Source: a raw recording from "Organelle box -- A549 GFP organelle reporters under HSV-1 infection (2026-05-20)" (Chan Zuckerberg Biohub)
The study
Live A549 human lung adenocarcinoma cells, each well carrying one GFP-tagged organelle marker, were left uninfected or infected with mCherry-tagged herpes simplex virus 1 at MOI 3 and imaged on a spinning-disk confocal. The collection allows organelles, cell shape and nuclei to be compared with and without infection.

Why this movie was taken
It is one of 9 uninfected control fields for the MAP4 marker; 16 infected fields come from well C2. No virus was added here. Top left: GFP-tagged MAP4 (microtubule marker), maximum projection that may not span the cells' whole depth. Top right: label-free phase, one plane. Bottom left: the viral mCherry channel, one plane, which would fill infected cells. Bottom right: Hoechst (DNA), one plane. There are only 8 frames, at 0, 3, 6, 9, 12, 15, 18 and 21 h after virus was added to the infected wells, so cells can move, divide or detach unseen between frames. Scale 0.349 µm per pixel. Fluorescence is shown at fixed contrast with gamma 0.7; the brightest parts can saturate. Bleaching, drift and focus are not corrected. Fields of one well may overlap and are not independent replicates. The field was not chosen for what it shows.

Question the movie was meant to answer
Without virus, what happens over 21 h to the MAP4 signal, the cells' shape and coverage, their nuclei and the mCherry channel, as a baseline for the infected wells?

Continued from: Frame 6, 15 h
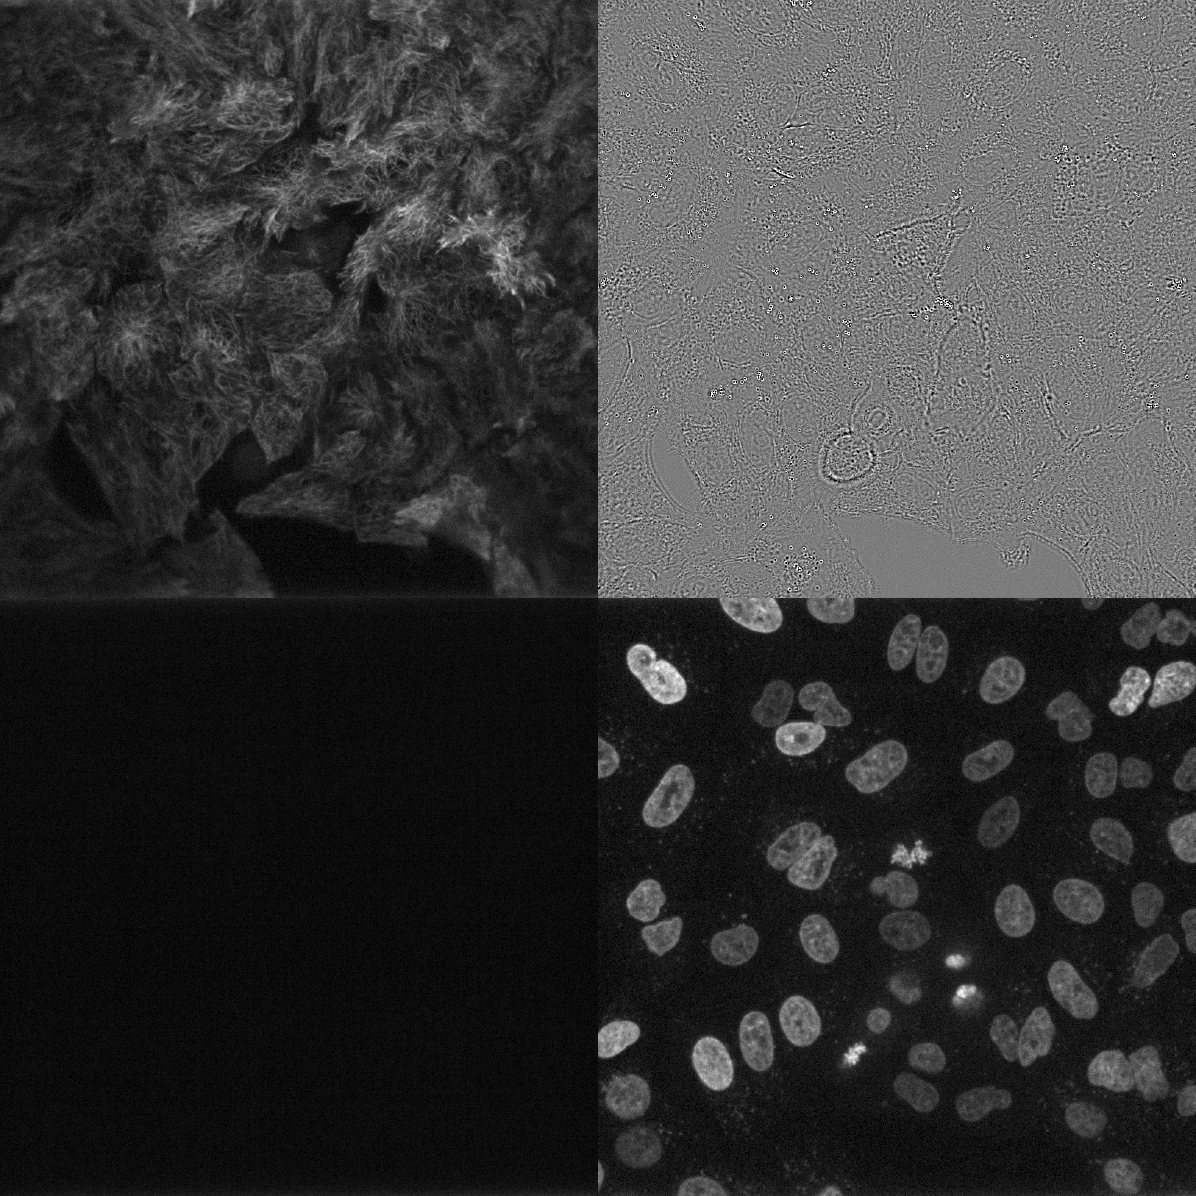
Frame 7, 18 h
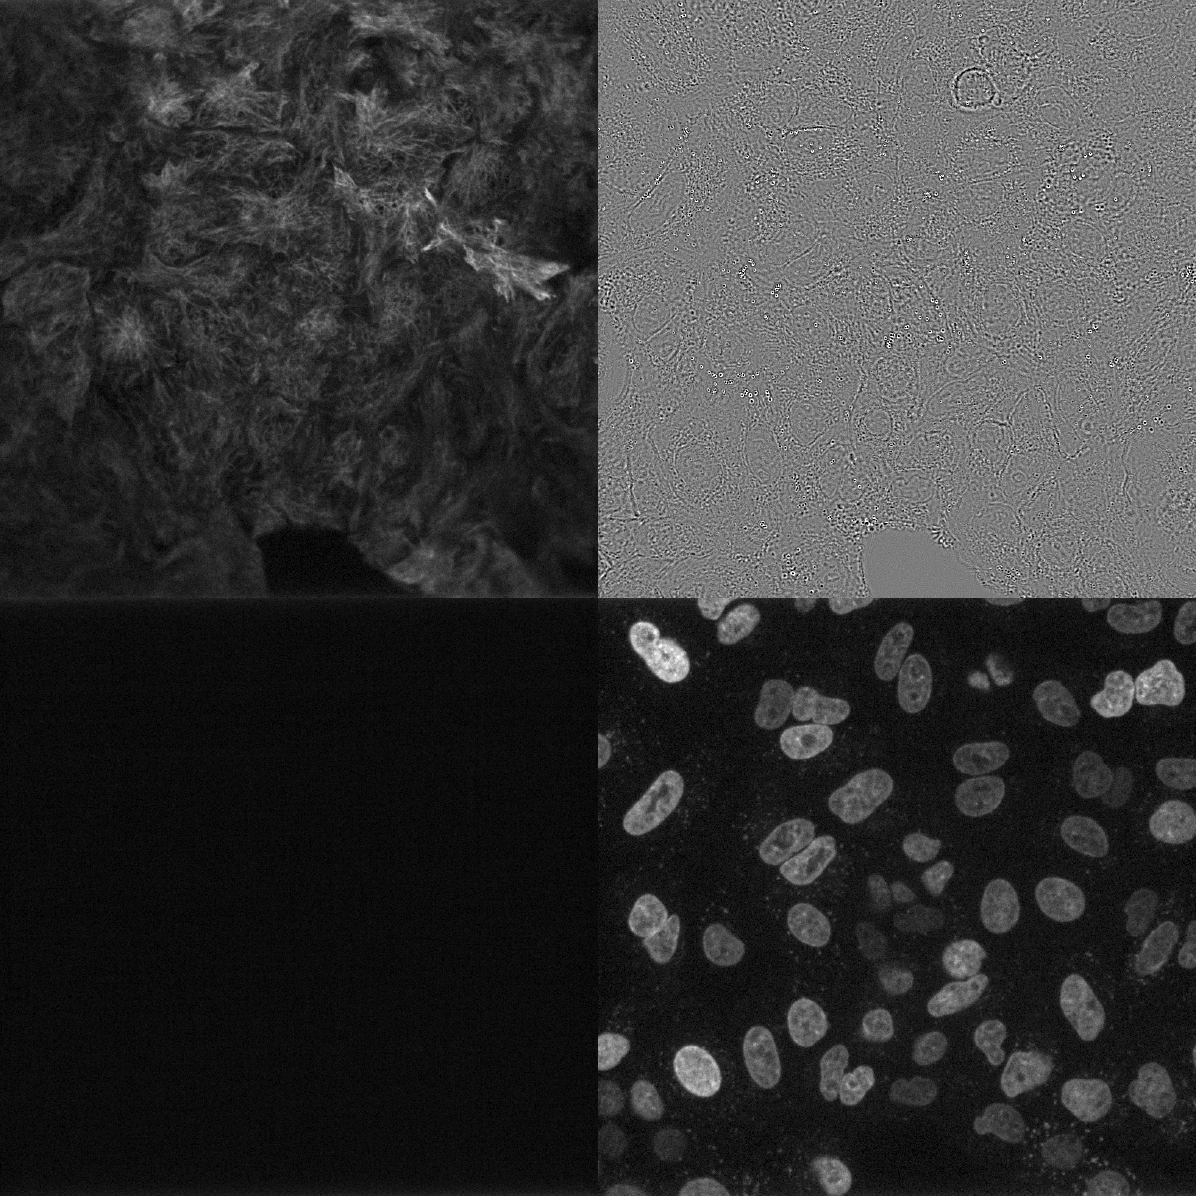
The mitoses caught at 15 h have been completed, and the daughters are back in interphase. The two compact masses at mid-sheet are now full, textured nuclei lying together. The rounded cell's clumped chromosomes have given way to two small adjacent nuclei, and the ragged central cluster to two more. This makes the early death I allowed for unlikely there. Chromosome segregation, nuclear reassembly and respreading therefore fit within 3 h, and the daughters still have growing to do.

Another cell, near the top of the sheet, has now rounded up; its oval nucleus has become two compact masses, probably telophase. In the crowded centre, four small or faint nuclei lie where one budded and one oval nucleus lay, so two more cells have probably divided unseen, although crowding could also have brought nuclei in or lifted them out of plane. Not every new pair is a division: right of centre, the probable sisters first seen at 3 h had drawn apart by 15 h and now touch again, evidently through migration.

Spreading and crowding have closed the left-hand lower gaps and shrunk the last one from both sides. MAP4 is dimmer but still filamentous, so network loss is not shown; the coarse-bundled cell has elongated further. mCherry stays dark.

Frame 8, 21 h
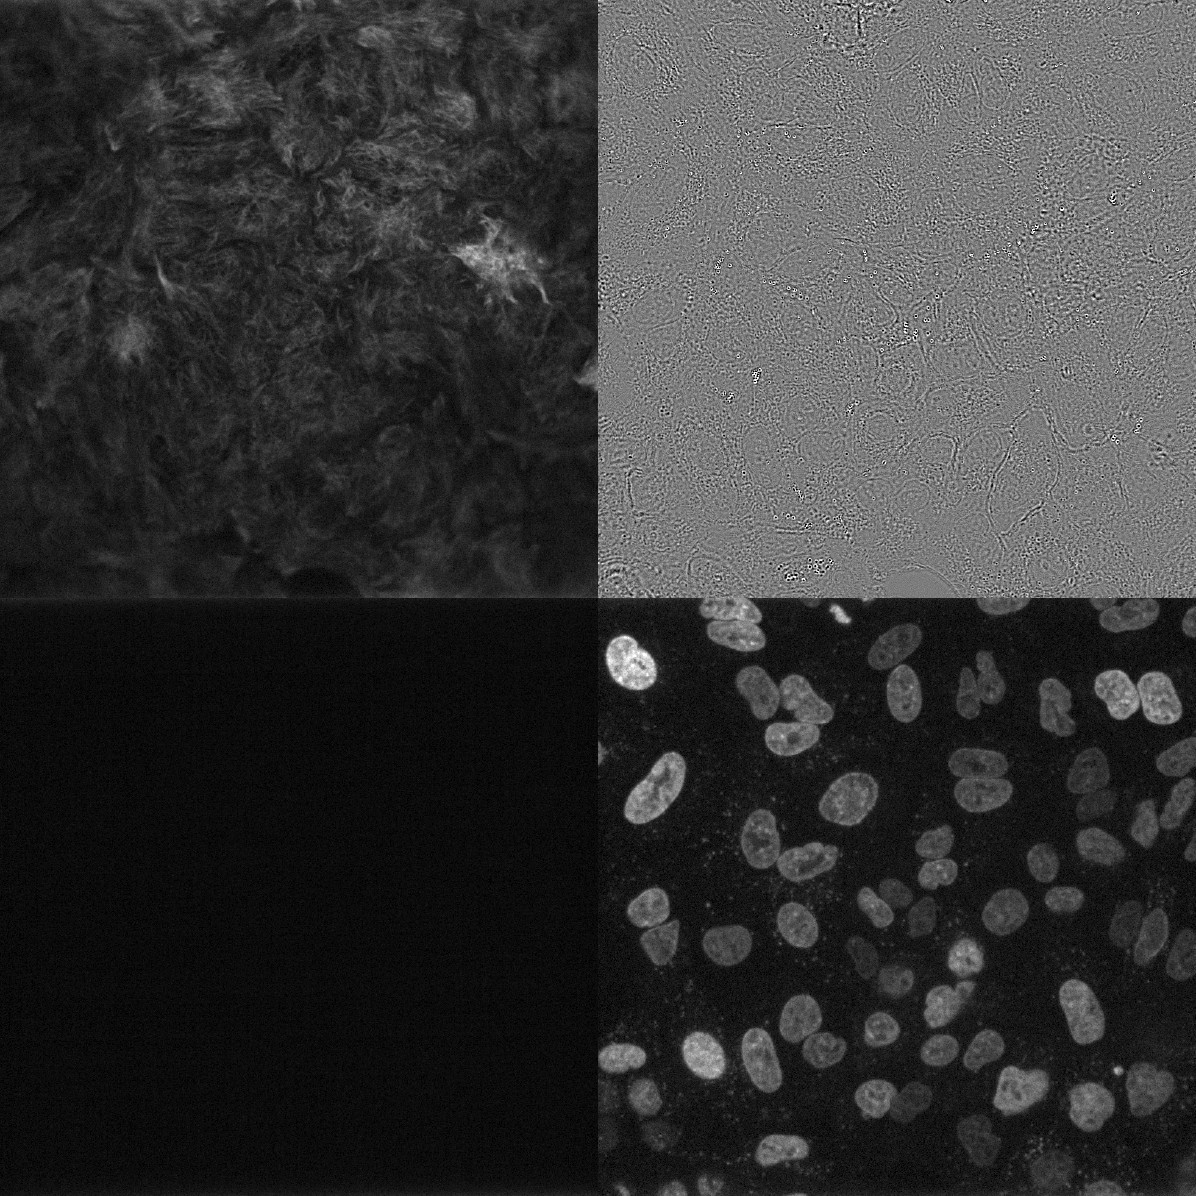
The uninfected cells are still dividing as the sheet nears confluence. The rounded cell near the top has flattened, and its two compact DNA masses have become lobed, textured interphase nuclei, confirming telophase. Right of centre, two smaller nuclei have replaced one oval nucleus, probably an unseen division. A cell at the upper edge now has a ragged, rounded outline and a bright DNA bar, probably a metaphase plate edge-on, though death is possible. One bright DNA speck at lower right could be a micronucleus or an apoptotic fragment.

The pair left of centre, together since 9 h, has swung from lying parallel to an angle, and a small pair above the lower gap has apparently separated, so sisters can move after division. Spreading has almost closed that gap: under 1% of the field is now bare. The coarse-bundled cell has contracted into a compact, ragged shape, so its elongation was reversible.

MAP4 is dimmer but filamentous, so its intensity is a poor baseline. The baseline is rather continued division, gap closure, irregular nuclei without virus, and persistently dark mCherry.

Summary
These A549 cells behave as a proliferating, migrating epithelium: protrusion carries free edges into bare substrate while division adds cells. Microtubules support both, forming an interphase array in spread cells and being rebuilt for mitosis. Cells advanced into the gaps from 3 h, and the lone cell in the upper gap had probably divided by 9 h. Its daughters then bridged the gap (12 h), which was sealed but for narrow slits by 15 h; the last lower gap was almost closed at 21 h.

Divisions continued throughout. A cell at the left margin was probably in mitosis at 3 h and was two cells by 6 h, when a probable midbody joined another pair. The compact DNA masses of 9 h had become interphase nuclei by 12 h. Several cells were probably in mitosis together at 15 h, with MAP4 reduced to a haze in two of them and no complete spindle. By 18 h paired interphase nuclei had replaced them. A probable metaphase plate at 21 h suggests that crowding had not stopped division. The three-hour interval leaves mitotic duration and some parentage uncertain.

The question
Partly answered. Coverage and nuclei are the clearest baseline: bare substrate falls from about 24% (0 h) to 12% (6 h), 5% (12 h) and under 1% (21 h), and nuclei rise from about 42 to about 80 by eye, including cut-off ones. That near doubling fits a published A549 doubling time of 23.6 h (PMC7781920), although migration across the field edge may contribute. Lobed nuclei, transient rounding and condensed DNA occur without virus (0, 9, 15 h), so none alone indicates infection. mCherry stays at its noise level in every frame.

MAP4 remains filamentous wherever it is resolved, but its brightness is low at 0 h, nearly lost at 3 h, highest at 6 h, dips at 9 h, recovers at 12 h and then declines. Sharpness follows it. Another field of this well is also blurred at 3 h but peaks at 12 h, so focus explains much of the swing and bleaching alone does not; thickness and expression remain unseparated. In one infected field shown at the same contrast, by contrast, mCherry climbs from 6 h, cells draw apart, Hoechst gathers at nuclear rims and MAP4 falls steadily. These are single fields, not a replicated comparison.

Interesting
1. One cell on the right carries coarse, bright MAP4 bundles from 6 to 21 h and was already among the brightest at 0 h; it changes shape around a single nucleus without an evident division. High GFP-MAP4 may over-stabilise its microtubules and perhaps delay division. EGFP-MAP4 promotes thick bundles in other cells (PMC10232483). The persistence is clear, the cause a guess. Test: relate GFP level to division, acetylated tubulin and nocodazole resistance.

2. The two left-margin daughters stay in contact from 6 to 21 h, whereas other probable sisters swing round, separate or meet again. Separate MAP4 arrays at 6 h and a boundary between the nuclei favour two adherent sister cells over one binucleate cell. Their pairing is fairly sure, the reason it lasts is not. Test: a membrane marker and E-cadherin label with imaging every few minutes.

3. Faint Hoechst puncta outside nuclei roughly double in density over cell-covered area between 0 and 21 h and are almost absent over bare substrate, so they belong to the cells. They might be dye in lysosomes, mitochondrial DNA or mycoplasma. The rise is fairly clear, though focus affects the count; the identity is open. Test: lysosome and TFAM co-labelling, mycoplasma PCR, and a Hoechst-free control.

